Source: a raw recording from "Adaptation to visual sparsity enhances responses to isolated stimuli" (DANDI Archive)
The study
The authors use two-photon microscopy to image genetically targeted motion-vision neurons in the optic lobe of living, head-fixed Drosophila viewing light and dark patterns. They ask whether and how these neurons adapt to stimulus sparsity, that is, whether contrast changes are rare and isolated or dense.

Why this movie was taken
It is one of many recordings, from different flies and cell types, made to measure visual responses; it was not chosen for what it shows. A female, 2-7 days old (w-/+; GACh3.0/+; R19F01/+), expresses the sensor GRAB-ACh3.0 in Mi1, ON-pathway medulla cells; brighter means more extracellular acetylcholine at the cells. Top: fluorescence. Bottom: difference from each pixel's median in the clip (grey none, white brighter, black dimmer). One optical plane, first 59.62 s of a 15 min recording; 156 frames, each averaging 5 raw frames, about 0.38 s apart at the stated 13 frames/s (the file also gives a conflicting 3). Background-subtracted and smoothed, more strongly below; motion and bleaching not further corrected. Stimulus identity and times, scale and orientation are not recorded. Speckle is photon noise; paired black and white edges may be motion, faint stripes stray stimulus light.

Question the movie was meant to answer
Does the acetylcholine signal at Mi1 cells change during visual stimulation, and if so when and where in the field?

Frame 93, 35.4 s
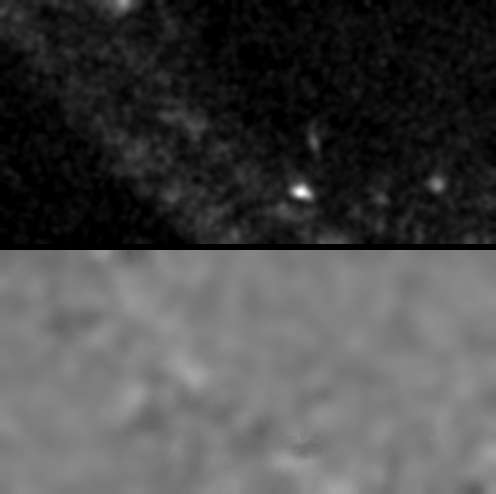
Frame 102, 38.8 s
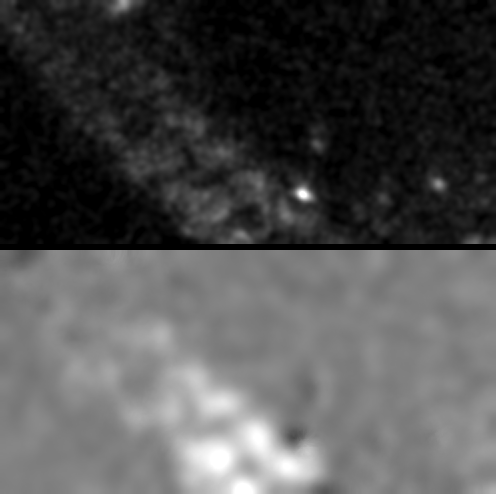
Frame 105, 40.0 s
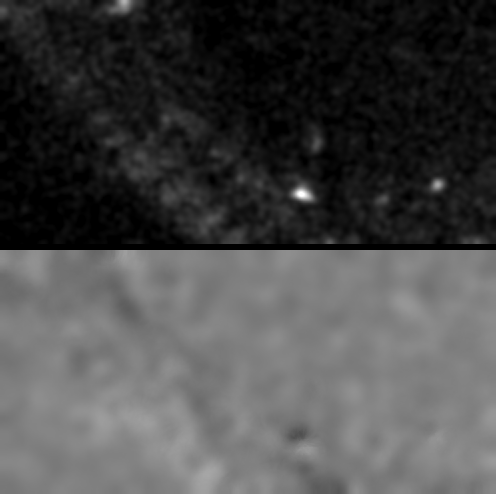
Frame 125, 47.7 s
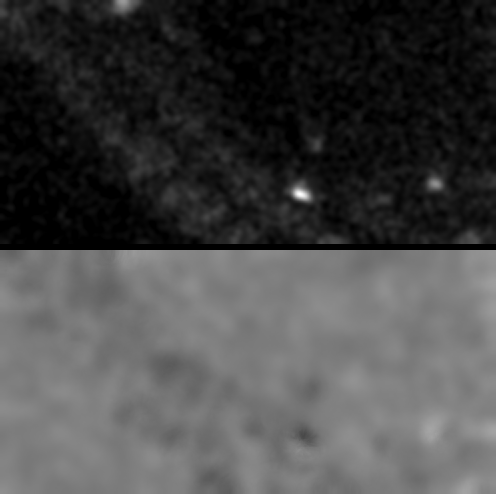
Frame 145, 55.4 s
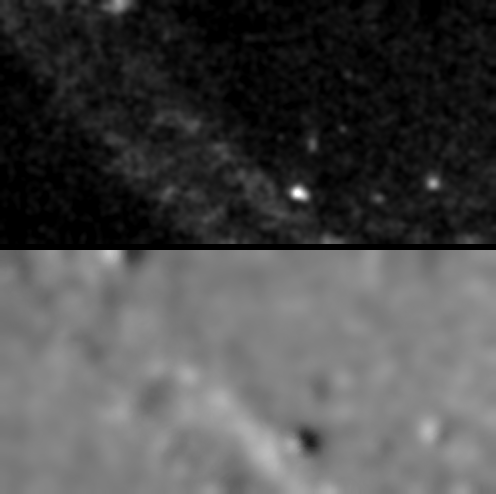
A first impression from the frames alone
Slow acetylcholine rises confined to one probable arbor layer. Seen: at about 35.4-38.1 s and 53.1-55.4 s the facing margin brightens for two seconds or more while the opposite margin stays near its median. All brief episodes and waves recruit both margins. Known: Mi1 arborises in several layers and has many cholinergic neighbours, including OFF-pathway lamina and Tm cells. Inference: if Mi1 spikes or graded signals alone supplied the transmitter, both output-bearing layers should tend to rise together. A one-layer rise therefore suggests a second cholinergic source, perhaps OFF-pathway or lamina terminals, detected on the Mi1 membrane. It could also be a dark or slow phase of the stimulus that is invisible to Mi1 itself. Tissue displacement is present in both periods. However, similarly strong edges on the brightest spot near 48.8-49.2 s came without such a rise.

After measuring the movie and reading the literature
Slow acetylcholine rise favouring one layer, one fly
In one fly, both of two slow acetylcholine rises around Mi1 visual neurons were two to three times larger in one of two visible layers; the slow rise recurs at matching times in two of three other measurable flies, but its preference for that layer is mostly within noise there.

Limits first: there is no stimulus log, layer marker, depth-motion measure or silencing here, so the cause of a layer difference is untested. The layer bias itself is shown in one fly and mostly failed to rise above noise in two others.

Mi1 is an ON-pathway medulla cell with arbors in several layers. Two parallel strata are visible, one facing the compact spots ('inner') and one opposite; which medulla layers they are is unknown.

In 2 of 2 named events the inner stratum brightens two to three times more than the outer: 19.7 and 20.0 against 9.0 and 7.4 raw units, while four waves give ratios of 0.91-1.25. Whole-image registration gives 0.30 against 0.10 and 0.31 against 0.09 dF/F. 'Confined to one layer' is too strong: the outer stratum rises weakly, and clearly at its lower end. Flicker also favours the inner stratum, 0.65 against 0.41, as large a difference though a smaller ratio.

The slow rise is very probably evoked. It recurs at matching times in rec_16123881 and rec_16123846, with inner traces correlated 0.70-0.83 across the three flies. It is absent in rec_16123699, and rec_16123752 was too noisy to use. The layer bias exceeds the largest quiet window in 1 of 4 whole-strip events in the two repeating flies.

Processing is unlikely to have made it. Background subtraction is uniform across a frame and cannot favour a stratum. Smoothing and averaging five frames blur the signal but act on both strata, which lie about 60 displayed pixels apart. Median subtraction was avoided in a check. A single plane leaves depth motion open, and a one-minute excerpt supplies only two events, chosen because they looked layered.

Why one stratum? In the main movie a linear filter from inner to outer predicts an outer value near 7.7 where about 0 was seen, some 2.3 single-frame residual SD; in the other flies the gaps are 1.5 SD or less. Remaining explanations are a threshold or gain difference in Mi1's own release, different visual positions, or another cholinergic input. Mi1 and Tm3 are both cholinergic, so an OFF or lamina source does not follow. A dark or slow stimulus phase would suit the record's abstract, but this is inference.

The source paper was not found. The nearest paper opened, PMC13211874, compares C2 and C3 calcium between layers and finds amplitude differences with similar kinetics. What is left as new is a stratum-biased acetylcholine signal at Mi1 in one fly. The next test is the full recording aligned to the stimulus, with Mi1 release silenced.

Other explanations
Overlapping judgements.
1. In-plane motion: 0.05. FOR: spot offsets up to 3-4 px. AGAINST; frames 136-138 have similar offsets without the rise.
2. Depth motion: 0.15. FOR: not measurable in one plane; the brightest spot dims at frames 95, 96, 98 and 143. AGAINST: no dimming at 97, 99 and 145, where the rise is strong; dimming at 134-135 without it; slow rise shared in time by two other flies.
3. Mi1's own release, with strata differing in gain, threshold or clearance: 0.4. FOR: Mi1 is cholinergic (PMC5435463); flicker favours inner as well. AGAINST: waves near 1:1; linear filter fails in the main movie; a threshold remains possible.
4. Strata sampling different visual positions, or tilt: 0.2. FOR: outer rises at its lower end during both events. AGAINST: at mid-band the waves recruit both strata almost together.
5. Unequal sensor density alone: 0.1. AGAINST: dF/F keeps the bias, waves do not show it.
6. Other cholinergic terminals, OFF-pathway or lamina (the first reader's idea): 0.2. Untested; ON-pathway Tm3 is an equal candidate.

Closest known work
Nearest: PMC13211874 (opened, passages). C2 and C3 calcium in several medulla layers: larger in M1, similar kinetics; C2 silencing changes Mi1 calcium. Same: layer-resolved visual responses in medulla columnar cells. Differs: calcium, other cells, amplitude scaling.
PMC5435463 (opened, passages): Mi1 and Tm3 are cholinergic T4 inputs with arbors in M9/M10. Anatomy only.
PMC6079023 (opened, passages): Mi1 calcium indicator in M8-10 during L1 activation; no layer comparison.
PMC8371135 (opened, passages): calcium in T5-input neurons, CT1 compartments. Other cells.
Left as new: an acetylcholine signal at Mi1 favouring one stratum, in one fly. Not found in checks, which search only titles and abstracts of open papers.

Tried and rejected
- In-plane motion as the cause: rejected. Bleaching: rejected, the rises are transient and late.
- Linear gain or slow outer kinetics: rejected in the main movie only.
- Repeat of the layer bias in other flies: mostly not above quiet variation.
- Cross-fly test of the inner-outer difference: p = 0.021, 0.271 and 0.021 among the three flies, and 0.917, 1.000 and 0.500 with rec_16123699; few independent shifts.
- In rec_16123881 and rec_16123846 the fixed wave window 102-103 favours outer (-0.26, -0.27 dF/F), because the wave timing and inner undershoot differ there; so near-equal waves are a main-movie result.
- The E1 window in rec_16123846 overlaps its two-layer wave (frames 99-101), and frames 97-98 of rec_16123881 brighten both layers.
- Registration script failed once, rewritten. A check was refused, no searches left.

